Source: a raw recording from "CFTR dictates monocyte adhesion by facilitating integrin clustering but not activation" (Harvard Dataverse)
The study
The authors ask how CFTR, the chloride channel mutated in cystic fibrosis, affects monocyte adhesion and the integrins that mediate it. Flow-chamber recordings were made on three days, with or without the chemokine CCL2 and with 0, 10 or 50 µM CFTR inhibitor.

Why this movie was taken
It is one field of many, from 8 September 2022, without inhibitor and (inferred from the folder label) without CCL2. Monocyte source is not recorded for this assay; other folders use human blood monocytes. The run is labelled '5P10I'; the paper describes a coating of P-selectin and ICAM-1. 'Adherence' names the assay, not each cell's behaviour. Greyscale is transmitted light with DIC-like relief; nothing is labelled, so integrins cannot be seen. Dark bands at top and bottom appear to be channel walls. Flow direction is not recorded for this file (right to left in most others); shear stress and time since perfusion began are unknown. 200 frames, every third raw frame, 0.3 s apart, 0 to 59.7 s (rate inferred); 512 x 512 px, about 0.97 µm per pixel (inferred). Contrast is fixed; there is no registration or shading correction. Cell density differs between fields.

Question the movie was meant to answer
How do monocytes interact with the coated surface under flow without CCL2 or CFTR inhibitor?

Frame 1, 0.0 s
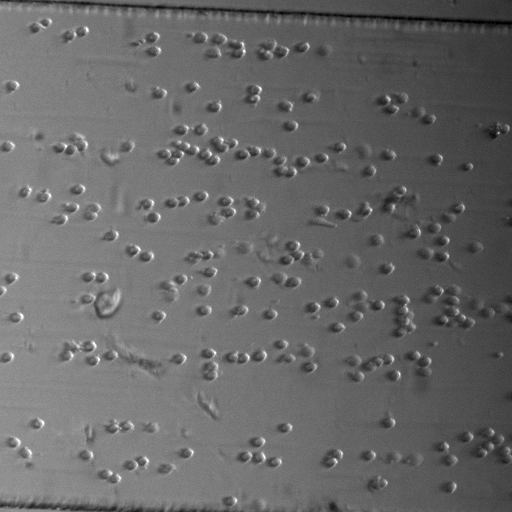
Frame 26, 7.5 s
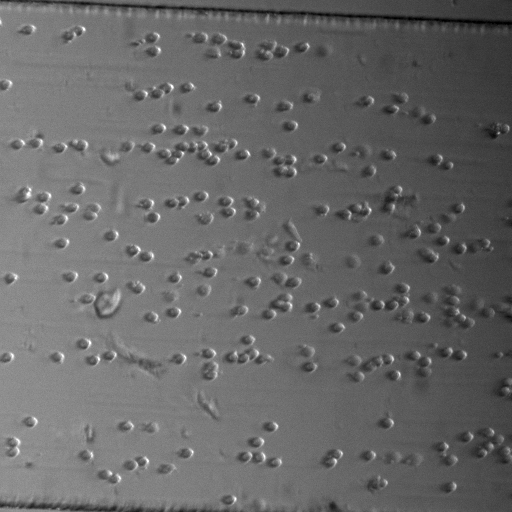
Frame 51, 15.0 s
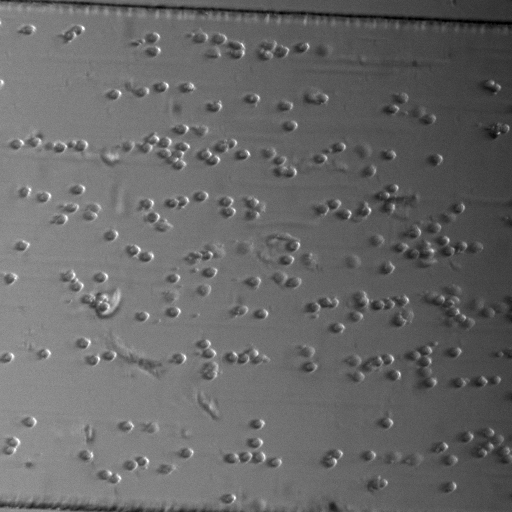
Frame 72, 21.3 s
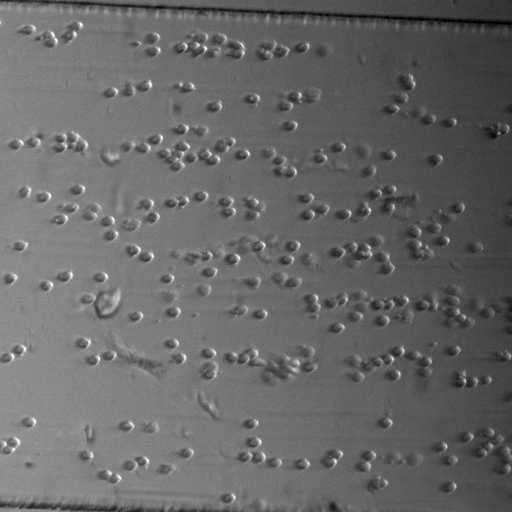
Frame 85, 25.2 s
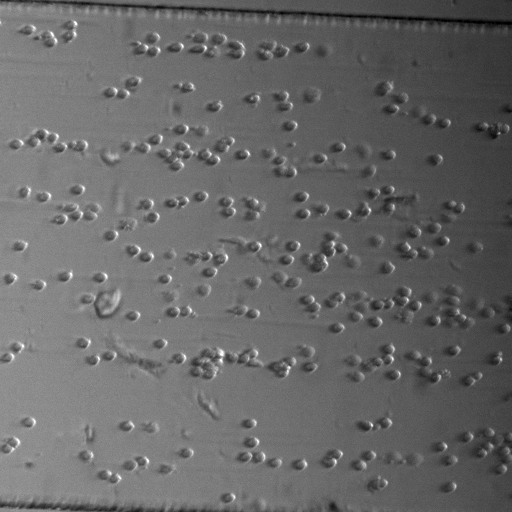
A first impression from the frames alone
Two monocytes creep almost steadily at about 1 µm/s for the whole minute, between arrest and ordinary rolling. Across the close-ups, both cells advance in nearly every interval and cover roughly 50-60 µm in 59.7 s, about 0.9-1 µm/s, with no jump like those of other movers. Neighbours in the same region stay fixed. The notes describe stop-and-slip movers and 2-3 µm/s rollers, not this persistent class. In known work, slow rolling at such speeds can require partly activated LFA-1 binding ICAM-1 as well as selectin bonds. These cells could therefore be the best candidates in this chemokine-free field for intermediate integrin activity. Very dense P-selectin bonds, or crawling that happens to run downstream, could look the same.

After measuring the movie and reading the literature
One slow steady roller, one stop-and-go cell
Of two white blood cells said to creep steadily at about 1 µm/s on a sticky surface under flow, one does and the other pauses for up to 8 seconds; similar steady slow cells appear in four of five other recordings, and nothing shows that they are a separate kind, though a rare kind could be missed.

What could not be tested comes first. No listed movie blocks beta2 integrin or omits ICAM-1, flow is not stopped, shear is unknown, and only every third frame is supplied. The proposed cause, intermediate LFA-1 activity, is therefore untested. The test for a separate class could be run, but a positive control shows it is weak.

The motion is real, but 1 of the 2 cells fits. Cell A covers 59 µm in the minute (0.99 µm/s), never staying within about 1 µm for more than 2.7 s, and keeps its pace along the particle's rim (0.98 then 1.02 µm/s). Cell B covers 50 µm, but holds for about 8 s and is nearly stopped in 14% of short windows. A second tracker gave 0.90 and 0.76 µm/s, probably through template lag. Drift is absent and arrested neighbours stay fixed.

In this field 146 of 242 long tracks are arrested and most movers stop and slip. A is the only one of 42 movers at 0.5 µm/s or faster with CV below 0.35, so it is conspicuous; but the ranking below it is graded and includes B. Similar steady slow cells occur in 4 of 5 other movies, 8 tracks, all confirmed by kymograph, one under CFTR inhibitor and none with CCL2, where movers are few. In four dense Rolling movies 13 of 650 smooth rollers are slower than 0.95 µm/s.

Whether these cells are a tail or a rare class is less certain than the plots suggest. One component was preferred in three of four dense movies, two in the fourth; the preference changes with excerpt length, and an injected group had to reach about 20-40 cells to be detected. A smaller class would be missed. The simplest account, about 70%, is a slow member of the ordinary rolling population beside a stop-and-go cell.

Excerpting matters: 9 tracks in this movie look A-like over 10 s, but only 1 over 20 or 30 s. The first reader's impression of two steady cells could have come from widely spaced frames; A's whole-minute record could not. Steadiness below 0.3 s is unknown.

The round shape and straight paths fit rolling better than crawling, though rotation was not resolved. Integrin help is plausible for any roller here: in neutrophil-like cells ICAM-1 slows P-selectin rolling through LFA-1 (PMC10164934). The source paper could not be opened; the record shows rolling was the assay's subject. Beyond that known effect, what remains is a description of one steady monocyte. Full-rate tracks with and without beta2 blockade would decide.

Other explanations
1. LFA-1/ICAM-1-assisted slow rolling: seen, nothing; inferred from known biology on this coating. Some integrin share in A is plausible (about 40%, compatible with the best account). A distinct intermediate-integrin class including A is about 8%, and one including both A and B less, since B pauses.
2. Crawling downstream: both cells are round with straight paths, and about 60 µm/min is well above usual monocyte crawling (established knowledge). About 4%. Body rotation could not be resolved, so rolling itself is inferred.
3. Local coating or flow difference as main cause: about 15%. A is mid-field and another cell upstream in its lane jumps and then arrests. Median roller speed varies little with height in the dense movies except NA Rolling 3, 2.53-3.83 µm/s. Shear is unknown, and A's own field differs strongly from the dense Rolling fields, so this is not excluded.
4. Tracking or drift artefact: excluded for A's and B's motion by stationary cells and kymographs.

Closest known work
Nearest: PMC10164934 (opened by passages): HL60 cells and neutrophils on P-selectin with or without ICAM-1. ICAM-1 lowers rolling speed and lengthens stops; LFA-1 but not Mac-1 blockade removes the slowing in ATRA-treated HL60. Same: substrate pair, slow rolling. Differs: other cells, known shear (0.1-0.5 dyn/cm2), blockade done, population means. Left as new: only the description of one steady monocyte and 8 similar tracks, with no mechanism.
PMC9692129 (opened by passages): P-selectin engagement extends neutrophil beta2 integrins within sub-seconds locally. Differs: neutrophils, integrin reporters.
PMC4928115 (opened by passages): tether breaks give microjumps in neutrophils rolling on P-selectin. Differs: mouse neutrophils, 10 dyn/cm2, side view.
PMC8113856 (opened by passages): review, little comparable.
PMC13685610 (opened by passages): same programme; roll-to-arrest in monocytes.
PMC3656870 (not opened, abstract only): THP-1 arrest through tethers on VCAM-1; different ligand.

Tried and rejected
Drift and repeated frames: rejected. Template tracker lag found against the detector. A separate group near 1 µm/s was sought by speed-versus-CV plots and mixture fits in six movies: mixed results and low power, so not decisive. My first wording, that the continuum met the reader's refuting condition, is withdrawn.
Excerpting: how many cells look A-like depends on length. In the main movie 9 tracks qualify over their first 10 s, 1 over 20 s and 1 over 30 s, so short close-ups can make stop-and-slip movers look steady. A's steadiness holds over the whole minute. Every-third-frame sampling hides steps shorter than 0.3 s, so A's smoothness is shown only at that scale; no averaging or projection is involved. Tracks >=20 s under-represent fast cells.
Particle contact does not change A's speed. Body rotation not resolvable.

